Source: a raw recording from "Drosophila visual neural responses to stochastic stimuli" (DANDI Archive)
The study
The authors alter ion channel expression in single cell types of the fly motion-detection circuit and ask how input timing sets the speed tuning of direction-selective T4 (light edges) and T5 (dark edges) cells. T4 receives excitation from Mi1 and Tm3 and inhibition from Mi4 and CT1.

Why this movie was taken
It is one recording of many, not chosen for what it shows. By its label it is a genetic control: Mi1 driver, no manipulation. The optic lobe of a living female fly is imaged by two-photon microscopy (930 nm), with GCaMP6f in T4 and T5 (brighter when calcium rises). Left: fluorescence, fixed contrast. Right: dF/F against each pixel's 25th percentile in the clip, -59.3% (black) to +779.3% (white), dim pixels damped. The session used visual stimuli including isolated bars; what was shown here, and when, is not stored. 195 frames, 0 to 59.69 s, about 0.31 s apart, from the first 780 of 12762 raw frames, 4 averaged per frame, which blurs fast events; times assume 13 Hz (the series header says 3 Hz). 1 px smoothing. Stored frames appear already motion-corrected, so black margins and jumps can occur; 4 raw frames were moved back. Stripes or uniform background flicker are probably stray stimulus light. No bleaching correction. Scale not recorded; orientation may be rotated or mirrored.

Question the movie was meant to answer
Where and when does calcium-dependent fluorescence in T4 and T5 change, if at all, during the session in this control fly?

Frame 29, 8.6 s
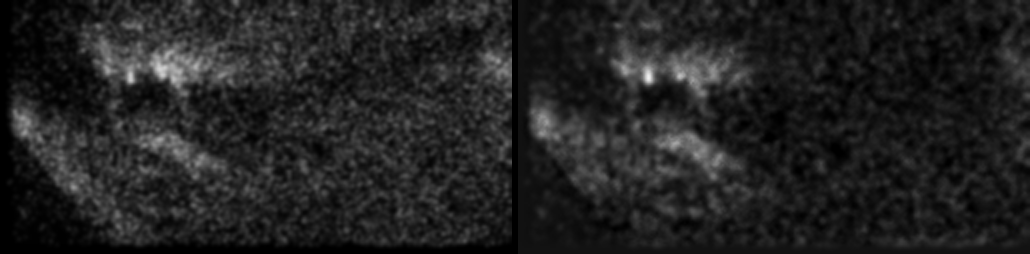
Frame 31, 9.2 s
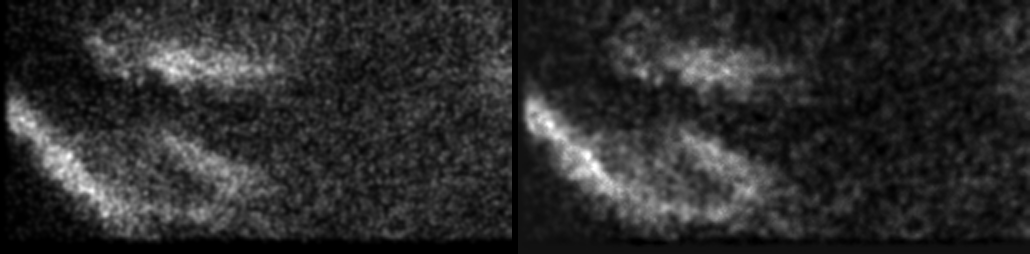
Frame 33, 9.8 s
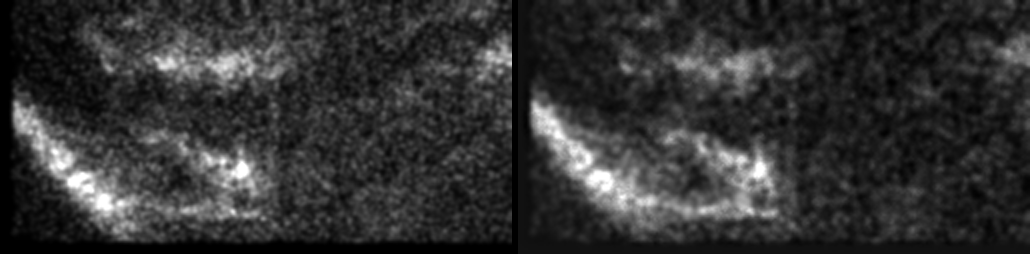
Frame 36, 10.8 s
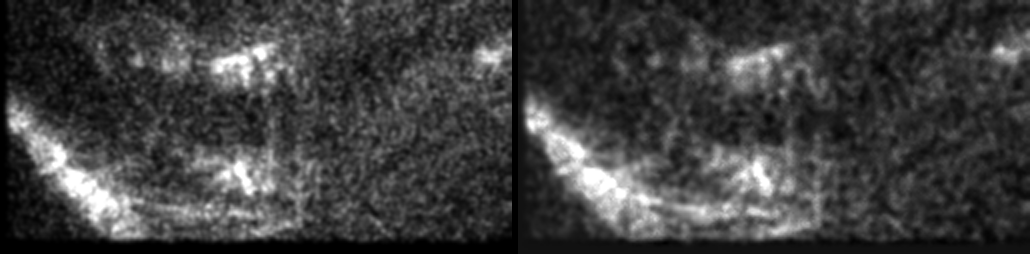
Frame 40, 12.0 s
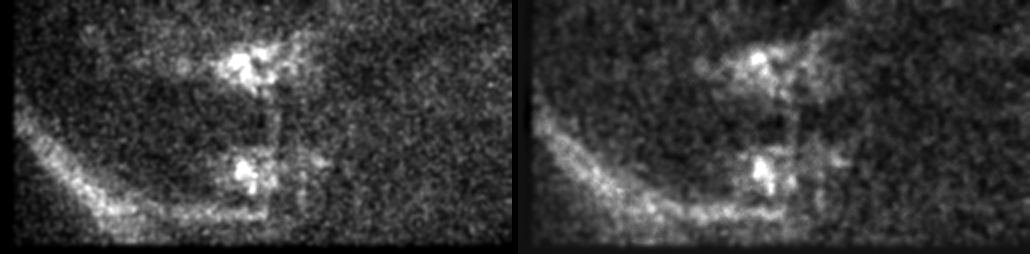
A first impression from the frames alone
Alternating layers respond as pairs, as expected if diagonal motion drives one horizontal and one vertical direction layer together. Seen: the upper and lower bands are active together and recruit columns inward at 8-11, 33-35 and 56.6-59.7 s. The level above the upper band and the level between the bands are active together at 25.5, 28.6-28.9, 32.3 and 52.3-52.6 s, and the in-between row travels toward the margin side at 24-26 s. In depth order the pairs alternate (2nd+4th, 1st+3rd), and all four depths show at 33.2 s. Known: the four lobula plate layers hold axons preferring front-to-back, back-to-front, up and down, in that order. Inference: motion oblique to these axes would drive layers 1+3, and its reversal layers 2+4, giving this interleaving. The notes report opposite travel but do not explain why two separated layers share a direction. Against it: patches near lower-band depth join the second pair at 25.5 and 28.9 s, and at 12.9-15.1 s the in-between layer is active mostly alone and spreads toward the margin side during brightening.

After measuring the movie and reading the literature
Four levels light up as two alternating pairs
In a narrow central strip of one fly, four stacked levels of motion-sensing nerve endings light up as two interleaved pairs (2nd with 4th, 1st with 3rd); this does not hold beside the strip or cleanly in five other flies, and what was shown to the fly is unknown.

The tests that would decide the explanation cannot be run: the stimulus is not stored and no marker identifies the layers. In addition, the pattern did not repeat cleanly in any of five other flies.

T4 and T5 cells send axons to the lobula plate, where each of four layers receives cells preferring one direction (established knowledge). The first reader saw alternate levels light up together and proposed that oblique motion drives one horizontal and one vertical layer at once.

What is seen is narrower. In a strip of central columns (x55-72), all four lower-band events come with the upper band, and all three in-between events come with the level above. Correlations are 0.94 and 0.81 within pairs and 0.00-0.18 across. The pairing survives removal of the gap signal, frame differencing and omission of stray-light subtraction. Averaging four raw frames could hide a short lag but could not link levels while skipping those between them. The strip was chosen after looking at the data.

Nearer the margin the pairing breaks: the level above fires mostly with the upper band, though the two may be unresolved there. Farther away, one event at 25.5 s involves all four levels. The bands travel away from the margin, but the in-between row travels the other way in only two of five windows, and at 23-27 s the level above travels opposite to its partner.

Stray light acts as a clock, with brightening at about 8-14, 32-38 and from 56.5 s and dimming at about 20.5-26.7 and 44.5-51 s. Activity repeats at 48.6-48.9 s here and in four of five others. The bands prefer brightening (index 0.46-0.57), the margin more so (0.69), and the second pair has no preference (0.05, -0.04). In the same columns the second pair is followed directly by the first within one brightening, and the second pair also fires in the dark at 28-29.5 s. One oblique motion and its reversal does not predict these.

The literature makes such pairing unsurprising. Diagonal gratings activate parts of the regions of both component directions (PMC5047565). Henning et al. found diagonal tuning in layers A and B, with up and down in C and D (PMC8769539); pairing of layers 1+3 against 2+4 follows without diagonal stimuli (inference). A brightening-driven T4 population seen at several compartments remains a serious rival for the first pair.

The source paper could not be read. I take the pairing as real in one strip of one fly, its cause as undecided (layers with shared direction components about 40%, strictly oblique motion about 10%), and the finding as a new case of a known kind.

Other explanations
1. Same-population anatomy, about 30%: the first pair, the margin and the thin bottom line are largely one brightening-driven T4 population seen at several compartments. FOR: (on-off)/(on+off) index 0.69 margin, 0.57 lower, 0.46 upper, against 0.05 above and -0.04 between; in other6 margin-lower r=0.90; vertical neurites join the bands. AGAINST: each T4 or T5 axon is known to serve one layer, and the bands look like separate plexuses; does not explain the second pair.

2. Several edges or local directions shown in sequence, driving two layers independently, about 15%. FOR: both pairs fire in succession at 32-36 s; the second pair's levels are in different columns at 23-24.5 s. Cannot be tested without the log.

3. Edge polarity (first pair light edges, second pair dark edges), about 10%. FOR: first pair strong in brightening. AGAINST: the second pair also fires at the start of brightening and in the dark (index near 0); T4 and T5 are known to share layers.

4. Projection, averaging, excerpt or motion artefact, below 5% for the pairing itself. 4-frame averaging (0.31 s) and smoothing could hide short lags and so exaggerate zero lag, but would blur neighbouring depths together, not link levels 25 bins apart while skipping those between. No projection is described. Without stray-light subtraction cross-pair values rise to 0.42-0.63 but within-pair values stay highest (0.96, 0.81). No shift over 6 display px. The 60 s excerpt holds only 1.2 stimulus cycles, so few events.

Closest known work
PMC8769539 (Henning et al. 2022, Sci Adv; passages read), the nearest. Same: GCaMP6f in T4/T5 lobula plate axons, light and dark edges, diagonal tuning in layers A and B so that each shares an up or down component with C or D. Differs: per-cell tuning with known stimuli; no statement in the passages read that alternate layers light up together. Left as new: only the co-activity of alternate levels in one strip of one fly.

PMC5047565 (Yue et al. 2016, PLoS One; most of the text read). Same: diagonal gratings activate T4/T5 terminals in parts of the regions of both component cardinal directions (e.g. overlap 34.8% backward, 48.1% downward; 5.6% and 3.0% for the others). This is the first reader's idea, published. Differs: known stimulus; no time course of level pairing.

PMC12488493 (Nature 2025; passages read): preferred directions are not globally cardinal; from T4 anatomy and H2 recordings.

PMC5582866 (abstract only): four subtypes with cardinal tuning in T4 and T5.

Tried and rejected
Gap regression, circular shifts, column mismatch, frame-difference correlation and no-subtraction control: pairing at x55-72 survives. Extending it to x36-55: fails. Extending it to x72-90: within-pair values are still highest (0.77, 0.89) but cross-pair values are 0.54-0.67. Replication in other6: withdrawn after the same-column test. Travel of the in-between row toward the margin as a rule: 2 of 5 windows only. Polarity index: explains the margin, not the second pair. Depth-correlation islands occur in all six movies, so islands alone do not show alternation. One edge per brightening: fails at 32-36 s.

